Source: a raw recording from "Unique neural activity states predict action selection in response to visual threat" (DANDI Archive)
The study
The authors show behaving adult Drosophila a looming visual object, a model of an approaching threat, while recording calcium signals across the brain. They ask how a visual threat changes brain activity and how brain state relates to the action the fly then takes.

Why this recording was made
It is one fly (fly-249, 5 days old) of a collection recorded in the same way; it was not chosen for what it shows and may be uneventful. The view is the central brain with the optic lobes at either side, by volumetric two-photon imaging of GCaMP6f (brighter when calcium rises). Left: fluorescence. Right: change from the first 1.5 s, orange up, blue down, black none, range ±4%. The movie averages 198 presentations (about every 7.6 s) and 150 µm of depth; single cells and single trials cannot be seen. It runs 0 to 7 s in 0.1 s steps, but volumes took about 0.53 s and time is smoothed. Loom: 2.0 to about 3.0 s, alignment good to about 0.5 s. Pixels 1.31 µm, enlarged from 7.8 µm sampling. Slow drift was removed; motion was not corrected. Faint mottling is photon noise, paired orange and blue edges can be brain movement, and an even change outside the brain is probably stray screen light. The fly's movements are not in the file; the picture may be rotated or mirrored.

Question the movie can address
Does fluorescence change around the looming stimulus, and if so where, when and in which direction?

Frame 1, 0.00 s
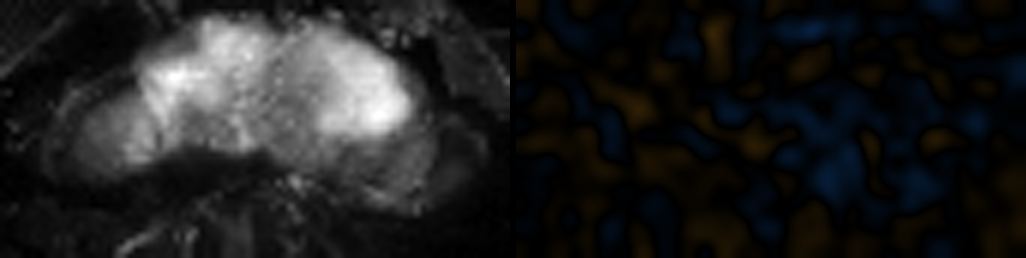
The fly's brain is at rest between threats, averaged over 198 approaches. Its central brain, a dense mass of synaptic neuropil, fluoresces brightly between dimmer optic lobes. The brighter neuropil on one side need not mean more activity there, since GCaMP6f level, brain tilt and tissue depth also set resting brightness.

In other work on flies, motion-sensitive neurons in the optic lobe feed visual projection neurons such as LC4 and LPLC2, which respond to an expanding dark edge. Their axons end in optic glomeruli at the sides of the central brain, where descending neurons pick up the signal and can drive freezing, turning or take-off. Walking and arousal also shift calcium across much of the fly brain, so a threat could change activity well beyond the visual pathway, upward or downward. The loom at 2 s tests this. GCaMP6f reports calcium, an indirect and slower proxy for firing, and inhibition shows only if it lowers resting calcium.

For now the neurons show no organised change: the faint rises and falls are patchy, ignore anatomical borders and continue outside the brain, as photon noise would. Because this moment belongs to the baseline, little deviation is expected. With looms every 7.6 s, that baseline may still carry some recovery from the previous one.

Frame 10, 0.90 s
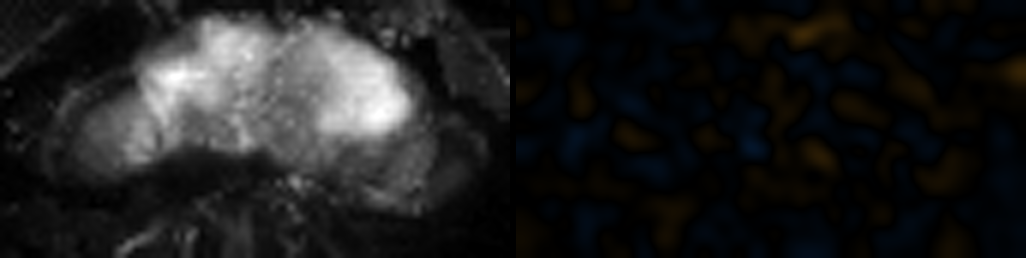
The fly's brain stays at its between-threat baseline, with no neuropil region rising or falling together during the first 0.9 s, more than a second before the loom. These frames also belong to the reference period, so little deviation is expected. The neurons are probably not silent. Spontaneous firing and bouts of movement would fall at different times in different trials, so they largely cancel across 198 presentations, leaving only activity tied to the stimulus cycle.

At the start, one side of the central brain and the adjoining optic lobe sat slightly below baseline, and that dip was gone by about 0.6 s. It could be the last recovery from the previous loom, but it is hardly stronger than the patches outside the brain, so I would not call it a response. Patches that last a few tenths of a second are expected from the slow volumes and smoothing, and need not be calcium transients. This flicker sets the level that a loom response must exceed.

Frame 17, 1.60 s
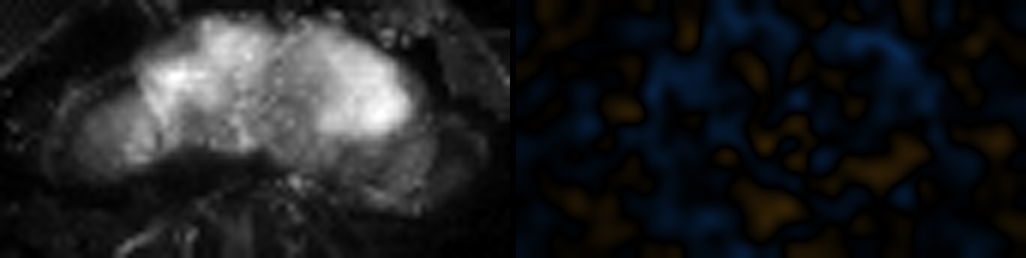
The fly's brain shows its first coherent deviation just before the nominal loom, but slight tissue movement could supply much of it, so falling neuronal calcium is not established. From about 1.2 s a thin band of decrease gathers along the outer rim of the brighter half of the central brain, reaching about 1% by 1.6 s. A shift of that half by only about 0.1 µm away from the rim would account for roughly half of this dip, because it takes bright neuropil out of the edge. A weaker increase lies across that half, where the bright neuropil meets dimmer tissue. The same shift would not produce that increase, so the two need not share a cause.

The opposite half of the central brain also dips faintly and more broadly, which movement explains less well. A real drop in calcium there remains possible, but similar patches outside the brain make it uncertain. With timing good only to about 0.5 s, plus temporal smoothing, the earliest effect of the loom could already be leaking in, perhaps a startle movement. It is too early to call this a visual response.

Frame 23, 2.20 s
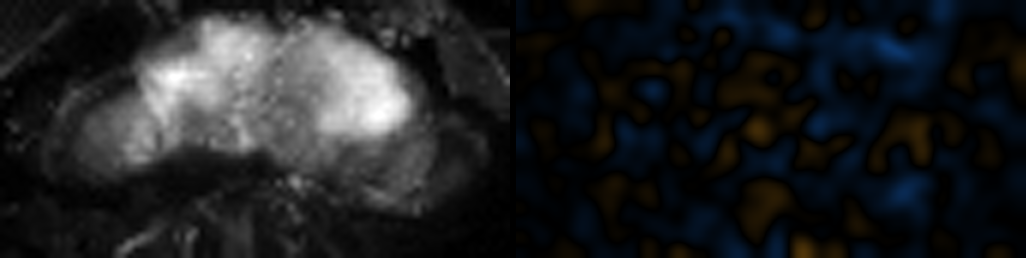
The fly's brain shows no clear response as the loom begins. The other half of the central brain has lost the broad, faint dip seen at 1.6 s, which broke into mixed rises and falls by 2.2 s. That dip was therefore probably not the start of a sustained calcium decrease. The decrease along the rim of the brighter half persists at about 1.4%, but it now spills past the brain surface, and the rise on that half's opposite edge remains. A slight shift of tissue could still supply about half of the rim dip, though not the opposite rise, so inhibited neurons are neither needed nor excluded. Small patches near the midline and in the adjoining optic lobe are no stronger than those outside the brain.

A weak start is plausible. In other work, loom-sensitive neurons such as LPLC2 respond to dark edges expanding outward from the centre of their receptive field (PMC12350164), so an early, small object may drive few cells. Their small glomeruli would also be diluted by averaging over 150 µm of depth, and GCaMP6f lags firing.

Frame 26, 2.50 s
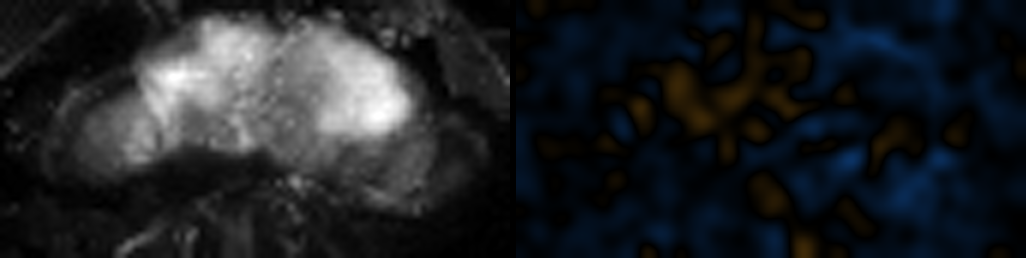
The fly's brain may be starting a weak response in the half of the central brain opposite the brighter one. Scattered rises there and near the midline join between 2.2 and 2.5 s into one band, strongest in the lateral neuropil. GCaMP6f there is only about 1% above baseline, no stronger than a patch outside the brain, but its growth within neuropil during the loom makes it a candidate. If it lasts, visual projection neurons or their targets could contribute, as could arousal or movement; this depth average cannot tell them apart.

On the other side, the optic lobe's decrease broadens while the rise along its border with the central brain shrinks. Reduced calcium is possible, but a faint decrease also spreads outside the brain. That probably reflects less stray screen light, perhaps because the expanding object darkens the screen, and it could deepen apparent drops while hiding small rises. The rim decrease persists, so tissue movement also remains possible.

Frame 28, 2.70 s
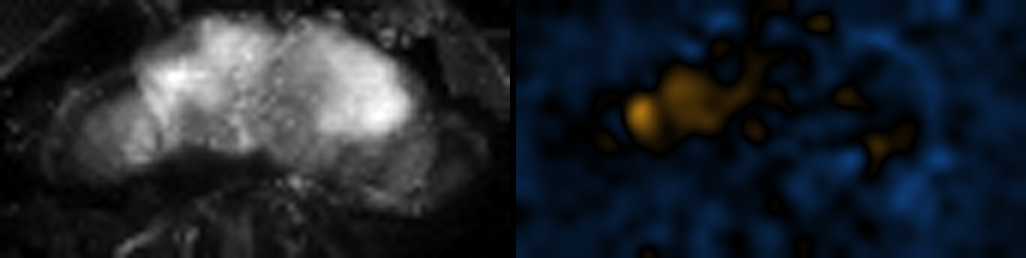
The fly's brain is now responding to the loom on one side: calcium is probably rising in the medial optic lobe, at its junction with the central brain, and in the adjoining lateral neuropil. The optic-lobe focus climbs fastest, from about 1% to 2-3% above baseline in 0.2 s, while the central area fills in more weakly and the two merge. The patch outside the brain that matched them at 2.5 s has faded, so noise is now a poor explanation. Movement also fits less well, because the dip beside the focus shrinks as the rise grows.

This is where visual projection neurons would leave the lobula and enter the optic glomeruli, so they and their targets are plausible sources, though the movie cannot identify them. The other side shows no matching rise. The object's position or uneven sampling of the tilted brain could explain that. The faint decrease outside the brain becomes more even, probably stray light, so the true rise may be slightly larger.

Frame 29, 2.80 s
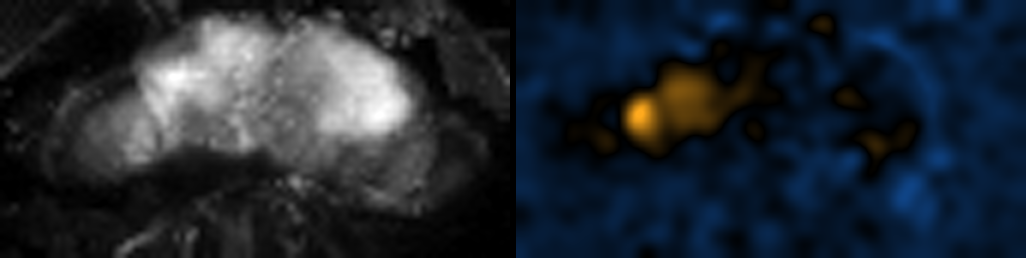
The loom response on one side is still building, with GCaMP6f at the medial edge of the optic lobe climbing to about 4% above baseline, the top of the display range. This focus strengthens in place rather than travelling, as expected if one compact neuropil, perhaps the lobula or an optic glomerulus, receives converging input from cells detecting the growing edge. Averaging over depth probably dilutes the signal, so calcium may rise more within the responding layers.

The adjoining lateral central brain also gains, to roughly 2%, while keeping its broad shape. Neurons downstream of the visual projections could produce this wider, weaker rise, but the smoothed volumes cannot show which region led, and arousal or movement could add to it. The dip beside the focus has now gone, leaving a rise with no paired decrease, which further weakens tissue movement as its cause.

The opposite side still shows only faint patches, and its rim decrease barely changes while the response grows, so the two probably have separate causes.

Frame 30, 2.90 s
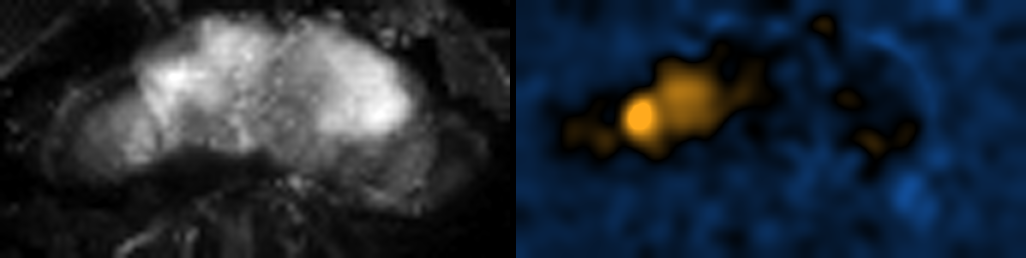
The loom response keeps strengthening on one side as the object nears full size, and the lateral central brain is now gaining clearly too. GCaMP6f there climbs from about 2% to nearly 3% above baseline. Its peak sits apart from the optic-lobe focus, across a weaker zone, so it is probably a second active neuropil rather than blurred light from the first. Targets of visual projection neurons, or other central neurons recruited by the threat or by the fly's movement, could supply it.

The medial optic-lobe focus has passed the 4% display limit over a wider core. The fluorescence itself, which is not clipped there, is about 5% above baseline and still climbing. GCaMP6f integrates calcium over successive spikes, so this rise need not mean that firing is still accelerating.

A faint rise farther out in the same optic lobe now nearly joins the focus, perhaps from more peripheral visual neurons. It looks weak partly because the change map damps dim tissue and stray light is being lost. Fluorescence there is already up by about 1.5%, so this rise is beginning to emerge from noise. The opposite side still shows no matching response.

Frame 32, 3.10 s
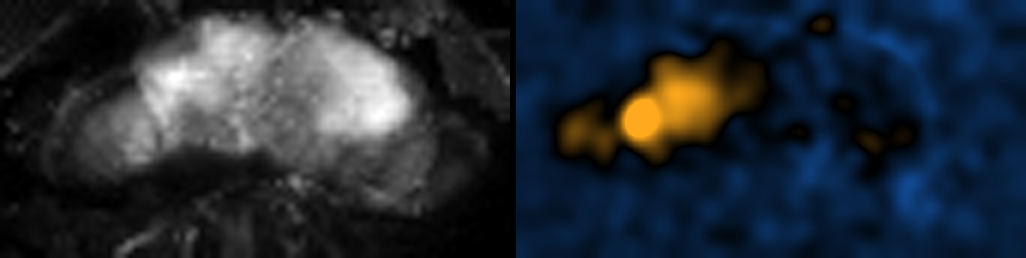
The loom response keeps growing on one side even though the object should have reached full size at about 3.0 s. GCaMP6f in the lateral central brain climbs from nearly 3% to about 4% above baseline, and the medial optic-lobe focus, clipped in the change map, reaches about 8% in the fluorescence itself without moving. Neurons may still be firing, driven by a lingering object, recurrent activity or the fly's own movement. However, indicator lag, slow volumes and the 0.5 s timing uncertainty could carry the rise past the loom's end without any continued drive.

The rise farther out in the same optic lobe now stands well above the noise, so more peripheral visual neurons are active too. The map shows only about 1.5%, but it damps this dim tissue. Fluorescence there is up by about 5%, a relative change comparable to the lateral central brain's. This rise trails the medial focus, but planes at different depths are scanned at different moments within each volume, so this is weak evidence of signal order.

The central response fades toward the midline, and the opposite side still has only weak, unchanged patches, so the threat has not produced a detectable brain-wide rise.

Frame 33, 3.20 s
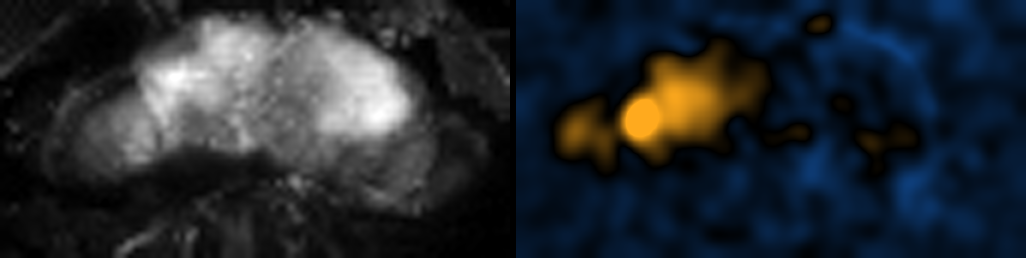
The loom response is levelling off in its two strongest regions: the medial optic-lobe focus holds near 8% above baseline in the fluorescence itself, and the lateral central brain stops climbing just under 4%. Calcium entry and clearance may now be roughly balanced there, as expected if the visual drive is weakening while GCaMP6f decays slowly. The outer part of the same optic lobe has not levelled. Its fluorescence rises from about 5% to nearly 7%, more than returning stray light would add, so it lags the other two by a tenth of a second or so. Its neurons could be driven slightly later, or its depth may simply be scanned later in each volume.

Outside the brain, the faint even decrease is lifting. If it is stray light, the screen is probably brightening again as the object disappears. That return would add slightly to every region, so the central plateau could hide a small fall in calcium, and the tiny gains near the midline and on the opposite side need not be neuronal. The rim decrease persists there, still without a matching loom response.

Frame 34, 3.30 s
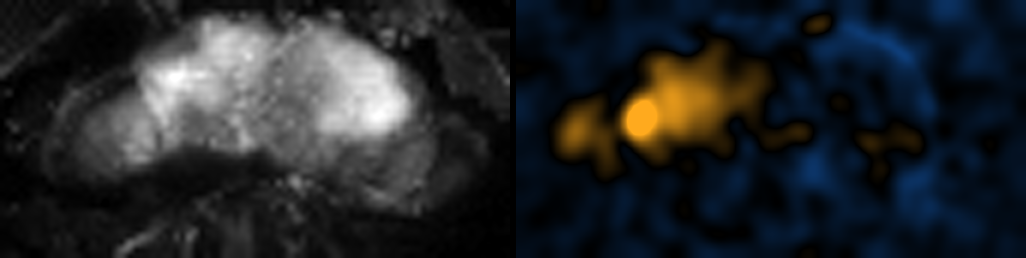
The loom response has begun to decline in the lateral central brain, where GCaMP6f slips from just under 4% to roughly 3-3.5% above baseline while keeping its shape. Calcium there is probably now being cleared faster than it enters, as expected once the object stops expanding and drive to these neurons weakens. The decrease outside the brain keeps fading, and returning stray light would add signal everywhere, so the true fall is probably slightly larger than it looks.

The medial optic-lobe focus still exceeds the display limit, but its clipped core narrows slightly, so it too has probably passed its peak. The outer part of the same optic lobe holds or gains a little. Its neurons could be active for longer, or respond to the object disappearing, but stray light could supply so small a gain.

The faint increases near the midline and on the opposite side grow only about as much as the background lifts, so they are not evidence of a spreading response.

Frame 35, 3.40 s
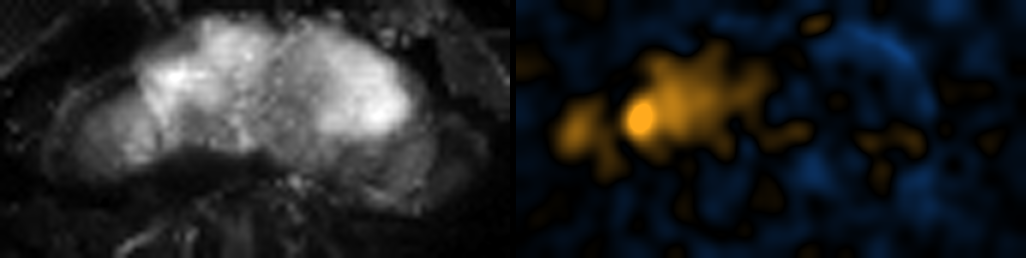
The loom response is now declining in both main regions. GCaMP6f in the lateral central brain drops from about 3.5% to just under 3% above baseline, and the clipped core of the medial optic-lobe focus shrinks by roughly a quarter in width. This supports the earlier suggestion that the focus has passed its peak. Both regions fade in place, so the drive to these neurons is probably ending, leaving calcium to be pumped out and the indicator to release it.

Losing about a sixth of the signal in 0.1 s suggests decay over roughly half a second. That is close to the volume time, so smoothing could set this rate as much as calcium clearance does. So prompt a fall gives no sign yet of a lasting arousal-related rise there.

The outer part of the same optic lobe barely changes while its neighbours fall. The still-lifting background adds about as much light as a small decline would remove, so its calcium has probably just begun to fall too, slightly behind the others. New faint rises also appear outside the brain, so similar ones on the opposite side remain unconvincing.

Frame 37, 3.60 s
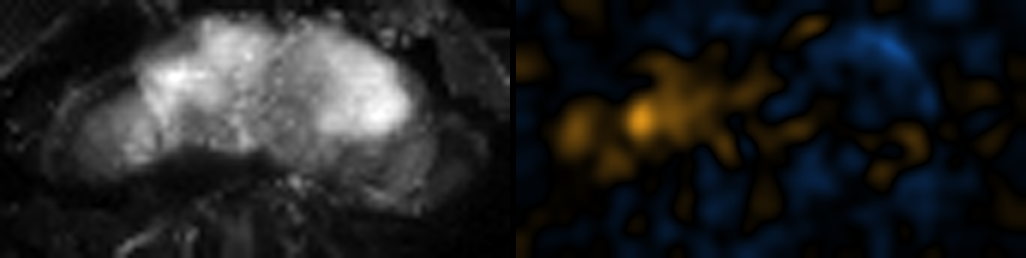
The loom response is subsiding quickly as calcium falls in all three responding regions. GCaMP6f in the lateral central brain drops from just under 3% to under 2% above baseline in 0.2 s, and the medial optic-lobe focus comes back below the 4% display limit to just over 3%. Both fade in place, so activity shows no sign of passing onward to another region. With drive from the loom gone, the neurons are probably pumping calcium out as the indicator releases it, though smoothing still limits what this rate means.

The outer part of the same optic lobe now declines too. Its fluorescence change shrinks by nearly a third in 0.2 s, about the same fraction as at the medial focus. This argues against much longer activity there. Its neurons seem instead to follow the same course slightly later.

On the opposite side, the rim decrease deepens slightly as the response fades. A small tissue shift could supply about half of it, and a local calcium drop remains possible for the rest.

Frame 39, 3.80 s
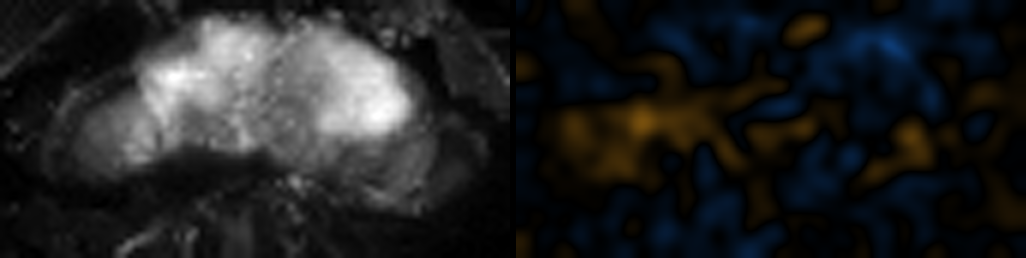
The loom response is collapsing as calcium in the responding neuropils heads back toward baseline, about 0.8 s after the object should have reached full size. GCaMP6f at the medial optic-lobe focus falls from just over 3% to about 2% above baseline in 0.2 s, and the lateral central brain from under 2% to about 1%. The outer optic lobe falls as steeply, losing nearly half of its remaining fluorescence change, so longer firing there is not needed to explain it. A faint, nearly even residue is left across the side that responded, where slow indicator decay could contribute, but it is now close to noise.

On the opposite side, a small rise of about 1% fills in where the optic lobe meets the central brain, roughly mirroring the focus. A late response is possible, but a patch outside the brain is as strong. A simple shift of that half would not brighten this border, so noise or a local deformation is likelier than whole-tissue movement. The rim decrease eases again, so its slight deepening at 3.6 s was probably flicker and poor evidence of a separate cause.

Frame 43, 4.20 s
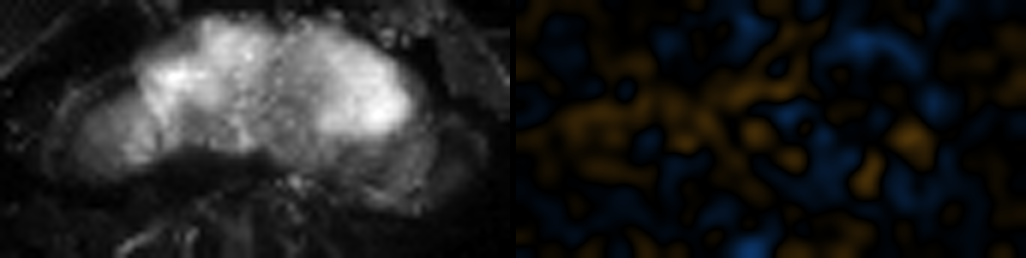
The loom response has almost ended about 1.2 s after the object should have reached full size, as calcium in the responding neuropils nears baseline. GCaMP6f at the medial optic-lobe focus drops from about 2% to 1% above baseline by 4.0 s and keeps falling, averaging only about 0.2% by 4.2 s, so the focus no longer stands out from its surroundings. A steady fall toward baseline fits drive that has stopped, with calcium cleared and the indicator unbinding, although smoothing also shapes it.

A faint band of under 1% still links the optic lobe and lateral central brain. Because it follows the tissue that responded, it could be the last of that signal, but it is breaking up and patches outside the brain are as strong. A small dip reopens beside the former focus. Calcium below baseline is possible there, but the dip is within noise.

The opposite side's small rise holds near 1% while the response fades, and the rim decrease persists beside it. A shift of that half would explain part of the rim dip but not the rise, so the rise is better treated as noise or local deformation than as a late response.

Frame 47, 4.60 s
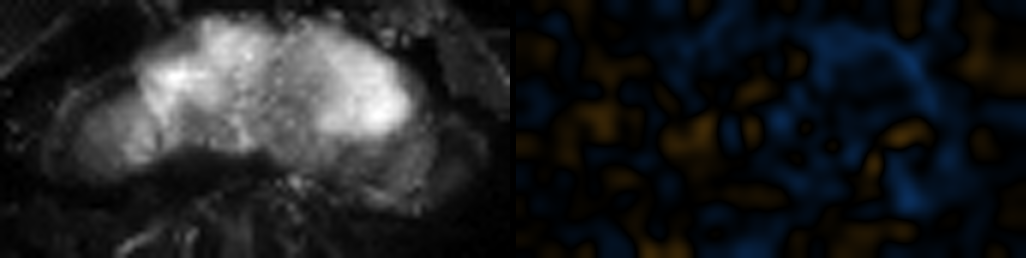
The loom response is over, about 1.6 s after the object should have reached full size, as calcium in the responding neuropils returns to near baseline. The faint band linking the optic lobe and lateral central brain breaks into isolated patches of about 1% or less, no stronger than those outside the brain. These neurons therefore show no sustained activity after the threat in this average.

A weak decrease now spreads in its place. On the opposite side it nears or passes 1% at the rim and in that side's optic lobe, but is only about 0.2-0.4% across the brighter half between them. A fainter dip covers the upper central brain on the side that responded. Because the rise at the optic-lobe border shrinks as the decrease broadens, a simple sideways shift explains this less well than before. Neurons could be less active, for instance if the fly moves less after the loom, but tissue moving in depth could also dim bright neuropil. The tissue-free surroundings stay mixed, so stray light is unlikely to explain it.

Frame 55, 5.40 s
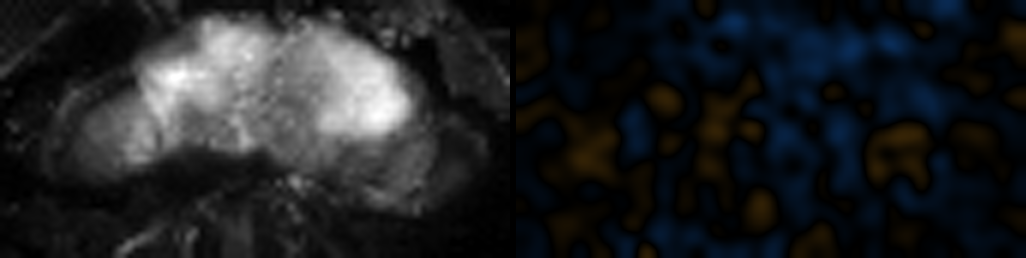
The fly's brain stays near baseline about 2.4 s after the object should have reached full size, and no neuropil shows renewed loom-related activity. Near the midline, small rises join and reach just over 1% around 5.0 s, then weaken by 5.4 s. Their brief course and shifting outline fit residual noise better than a second wave of firing, although a weak delayed response cannot be excluded.

On the opposite side, the rise at the optic-lobe border spreads over part of that lobe where calcium seemed low at 4.6 s. The reversal weakens my earlier suggestion of reduced activity there. The decrease along the rim of the brighter half loses its arc shape and becomes a patchy dip of about 1% across the upper central brain, spilling past the brain surface. Lower calcium remains possible, for example if the fly becomes quieter, but changing tissue position or stray light could also contribute.

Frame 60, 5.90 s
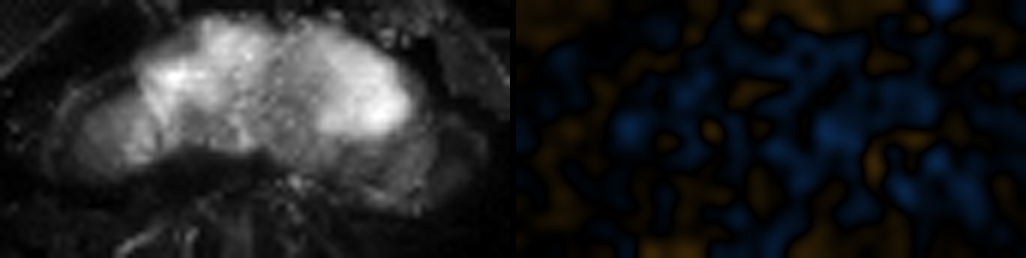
The fly's brain remains near baseline about 2.9 s after the object should have reached full size, with no second rise in calcium. The small increases near the midline largely break up, and the weak rise in the optic lobe on the side that responded fades too, so neither looks like delayed or sustained firing.

On the opposite side, the rise at the optic-lobe border shrinks to a thin rim while the adjoining lobe dips by about 1%. That lobe has now gone down, up and down again since 4.6 s without a new stimulus, which fits residual noise or tissue movement better than a late visual response.

Faint decreases now cover much of the central brain, while parts of the surroundings rise slightly. Slightly lower calcium is possible, perhaps because the fly is quieter than during the reference period. But the dips are patchy and no larger than about 1%, and the decrease across the upper central brain is weakening, so I would not call this suppression.

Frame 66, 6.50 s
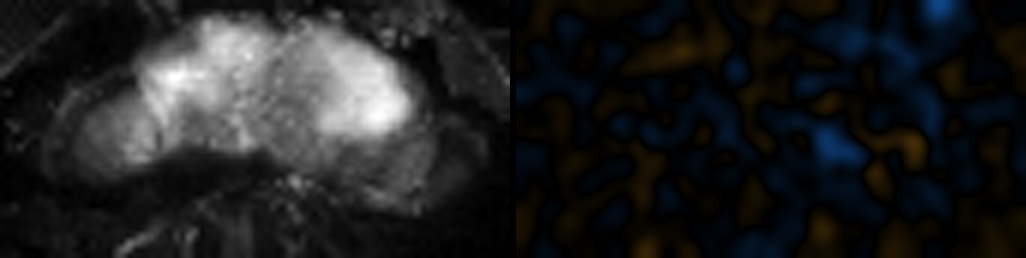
The fly's brain stays near baseline about 3.5 s after the object should have reached full size, with no sign of late loom-driven activity. The broad, faint decrease across the central brain averages only about 0.3% at 6.2 s and breaks up by 6.5 s, and the dip in the opposite optic lobe weakens. This argues against a lasting drop in calcium and fits the earlier caution about calling it suppression.

One decrease does persist: at the lower, inner edge of the brighter half, GCaMP6f sinks to roughly 1.5% below baseline by 6.3 s and stays there. Reduced firing there is possible, but a stronger decrease sits outside the brain. The neighbouring rise along the optic-lobe border regrows alongside it. Such a pair can come from movement at the edge of bright neuropil, but a common shift of this half explains little of the pattern, so noise is at least as likely. A weak new rise along the upper rim of the side that responded lies away from the former optic-lobe focus, so it too is probably an edge effect or noise rather than renewed visual drive.

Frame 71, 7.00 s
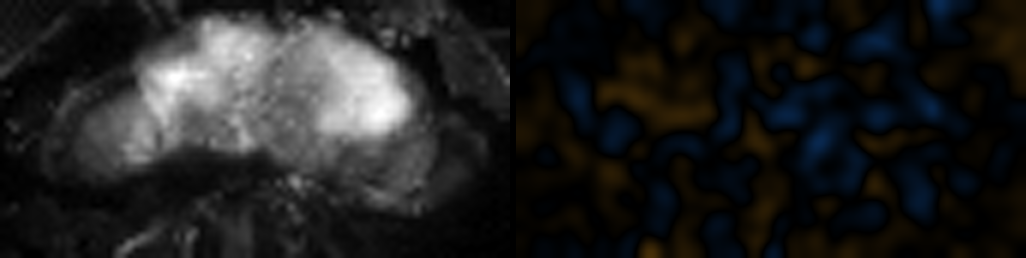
The fly's brain ends the movie near baseline, about 4 s after the object should have reached full size and some 2.6 s before the next loom. On the side that responded, the weak rise at the upper rim extends from 6.7 s into the lateral central brain, reaching just under 1%. These neurons could be slightly more active again, perhaps with movement. However, the rise spills past the brain surface, the adjoining optic lobe dips instead, and no stimulus is due, so noise or an edge effect is likelier.

On the opposite side, the decrease at the inner edge of the brighter half and its neighbouring rise weaken together. Fading noise would do this as readily as tissue settling back. Faint dips around them remain patchy and within noise.

Across the movie, therefore, only the one-sided calcium rise in the optic lobe, at its medial edge and farther out, and in the lateral central brain clearly follows the loom. It had largely cleared by 4.2 s, with no convincing sustained change or suppression afterward.

